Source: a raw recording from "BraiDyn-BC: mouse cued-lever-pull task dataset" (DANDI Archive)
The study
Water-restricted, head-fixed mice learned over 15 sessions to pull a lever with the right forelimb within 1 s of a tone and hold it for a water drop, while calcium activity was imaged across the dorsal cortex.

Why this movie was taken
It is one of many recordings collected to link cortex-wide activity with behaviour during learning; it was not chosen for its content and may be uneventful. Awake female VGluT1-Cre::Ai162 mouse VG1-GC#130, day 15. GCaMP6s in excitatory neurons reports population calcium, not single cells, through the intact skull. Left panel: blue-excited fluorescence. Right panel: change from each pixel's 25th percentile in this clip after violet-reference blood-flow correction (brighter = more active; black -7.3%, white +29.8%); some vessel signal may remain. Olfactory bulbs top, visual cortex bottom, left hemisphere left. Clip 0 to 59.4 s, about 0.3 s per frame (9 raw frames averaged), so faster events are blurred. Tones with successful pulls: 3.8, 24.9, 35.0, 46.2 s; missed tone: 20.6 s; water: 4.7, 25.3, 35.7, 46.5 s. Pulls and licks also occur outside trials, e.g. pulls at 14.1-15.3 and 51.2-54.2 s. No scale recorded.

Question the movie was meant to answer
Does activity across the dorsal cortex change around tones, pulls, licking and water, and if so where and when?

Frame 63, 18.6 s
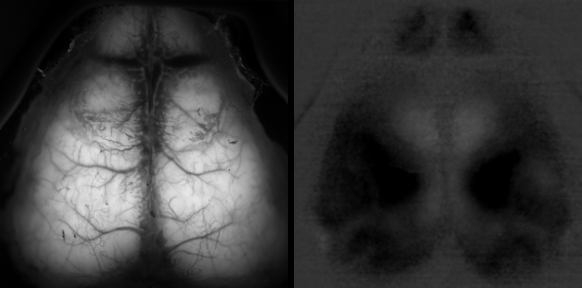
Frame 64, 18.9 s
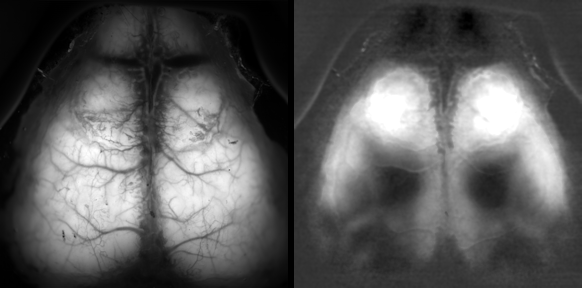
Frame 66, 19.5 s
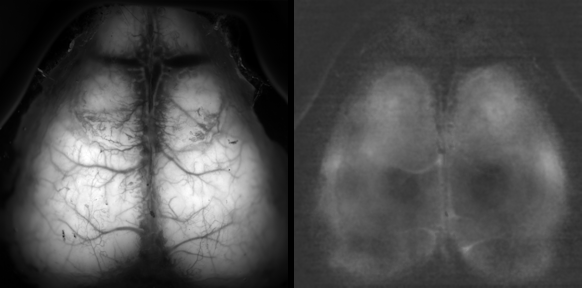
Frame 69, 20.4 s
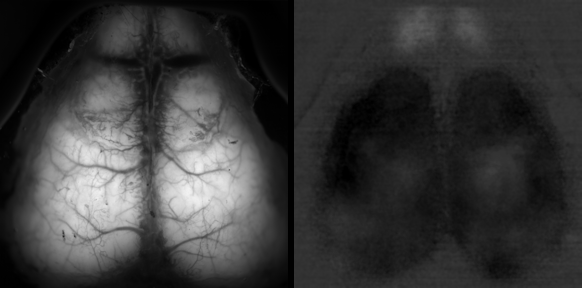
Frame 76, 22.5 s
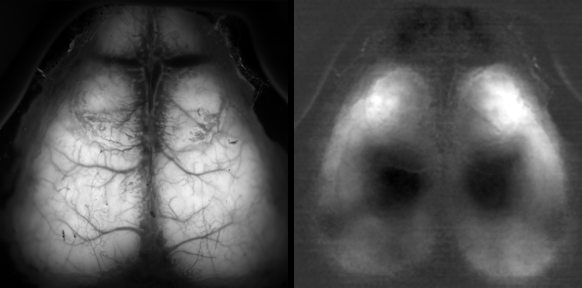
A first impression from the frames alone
Near-synchronous frontal burst from a quiet cortex at lick onset, far larger than other lick-bout onsets. Frames: between 18.6 and 18.9 s, frontal/motor cortex goes from just below reference to the top of the display range on both sides, then falls to about a third by 19.5 s. Earlier notes report that the unprocessed fluorescence rises almost as much, that licks start at 19.0 s, and that other lick bouts gave about half this frontal rise or less. Known: brief, large, synchronous events occur in some GCaMP6 lines [PMC5604087], but this genotype was not among those tested there. Inference: this is either a lick-initiation burst amplified by the quiet state before it, or an abnormal synchronous discharge that evokes a mouth movement. The notes say similar steps occur on day 2 and in another mouse of this genotype, so the event is not unique, but its cause is open.

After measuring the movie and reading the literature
Brief frontal brain flashes, not always with licking
In one mouse the front of both brain hemispheres flashed abruptly and faded within about a second, in two of its three recorded clips and not always with a recorded lick or pull; the flashes look like abnormal bursts known from some other calcium-indicator mice, but a brief movement could also explain them.

What could not be tested comes first: there is no electrical recording, face video, full-rate imaging or whole session here, so the cause of these flashes is open.

What is seen is solid. Between two 0.3 s frames the frontal and motor cortex of both hemispheres goes from -0.1% to at least 27%, with a band along the lateral margin. Unprocessed fluorescence rises 28.7%, equally on both sides, without image shift. It then falls below baseline. Nine other lick onsets in this clip gave steps of 2.2-7.6%, and 69 onsets in six clips have a median of 4.1%.

The link to licking is partial. A second flash with a similar map (r = 0.89) at 22.5 s has no lick or pull within 1.2 s and the body is quiet. On day 2 the same mouse flashes at 25.8 and 44.7 s with licks and pulls, and at 47.7 s with no lick and a pull 0.5 s later. Mouse #78 has three smaller ones. Of these eight, four fall within 0.3 s of a lick onset, more than shifted times give (1.04 expected, p = 0.010). So the flashes are neither confined to licking nor independent of it.

The amplitude-against-width test was run on unclipped raw fluorescence. Four of 104 peaks are both taller than 25% and narrower than 0.8 s, all in mouse #130, on 2 of its 3 clips. But narrow peaks continue down through 21.8, 18 and 16%, the tallest wide peak is 22.5%, and the cut was chosen afterwards. A separate class is suggested, not shown. Nor is the map special: smaller ordinary steps share it (r up to 0.90).

The nearest known result is the epileptiform activity of other GCaMP6 lines (PMC5604087): brief, antero-lateral, bilateral. Those events were more frequent, confirmed electrically, and not tied to behaviour; Ai162 was not in its tables. The dataset paper says its animals showed none, citing a plot I could not see.

I put an interictal-like discharge at 0.42, a brief motor or orofacial burst at 0.35 and a micro-arousal at 0.18. The claim covers one mouse at full size, with weaker look-alikes in a second and none in two others. Frame averaging, clipping and baseline choice could not have produced the one-frame step, though averaging hides its true width and its order relative to the lick.

Next step: full-rate frames and face video at 18.5-19.5 and 22.2-23 s, then a whole-session prominence-width plot for each animal.

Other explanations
1. Brief real motor or orofacial burst (lick start, jaw or whisker twitch, posture), 0.35. For: 4 of 8 flashes within 0.3 s of a lick onset (p=0.010), frontal and orofacial field, graded sizes. Against: 22.5 s has no lick or pull within 1.2 s and load 0.2; 47.7 s no lick, load 0.1; 66 of 69 lick onsets have steps under 13%. Unlogged facial movement not excluded.
2. Micro-arousal or slow-wave-like down-to-up transition, 0.18. For: one frame before 18.9, 22.5 and 44.7 s the olfactory bulb is at the 5th-8th percentile and trunk cortex at the 1st-15th. Against: the signal drops below baseline within about 1.5 s; before 25.8 and 47.7 s the bulb was at the 42nd and 22nd percentile.
3. Lick burst amplified by prior quiet, as a general rule: not supported (69 onsets; gap rho 0.15, p=0.23; prior global signal rho -0.15, p=0.20; prior frontal signal rho -0.20, p=0.096). The two largest lick-onset steps did start from a low cortex, so a rare state dependence is not excluded.
4. Optical, motion or blood-flow artefact, <0.03.

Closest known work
PMC5604087 (opened) is nearest. Same: brief, >10% dF/F, antero-lateral, bilateral, weak in visual cortex, seen by widefield. Differs: Ai162 not in its tables, rate 0.1-0.5 Hz, electrical confirmation there, no obvious behaviour there while half the flashes here fall at lick onsets. Left as new: look-alike events in one Ai162 mouse, of unproven cause.
PMC12307678 (opened in passages): source; reports none.
PMC8285666 (opened in passages): normal lick-initiation activity in ALM and tongue/jaw motor cortex; supports the motor rival.
PMC7332290 (opened in passages): lick-related widefield GCaMP6 imaging; no match in the passages read.
PMC11603655 (term search only): no match.
PMC5550430 (abstract only): drug-induced interictal events much larger than normal responses.
PMC6086366 (from memory as a possible reporter-line paper): not in the open collection.

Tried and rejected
Artefact: rejected. Uniqueness to one lick onset: rejected. General amplification by quiet: not supported. A clean separate class: not established; the 25% cut was chosen after seeing the plot, and sizes are nearly continuous. Independence from licking: rejected at 0.3 s. A distinctive map: rejected. Ai162-specific reports: none found.
Processing: averaging 9 raw frames blurs and can only lower and widen a brief peak, so it cannot create one, but it sets the apparent width and hides order. Display clipping understates the corrected peak; a check used unclipped raw data. The baseline is per clip, which rescales sizes between clips but cannot make a one-frame step. Excerpts are one minute each from 30-minute sessions, so rates and 'absence' in a clip are weak.

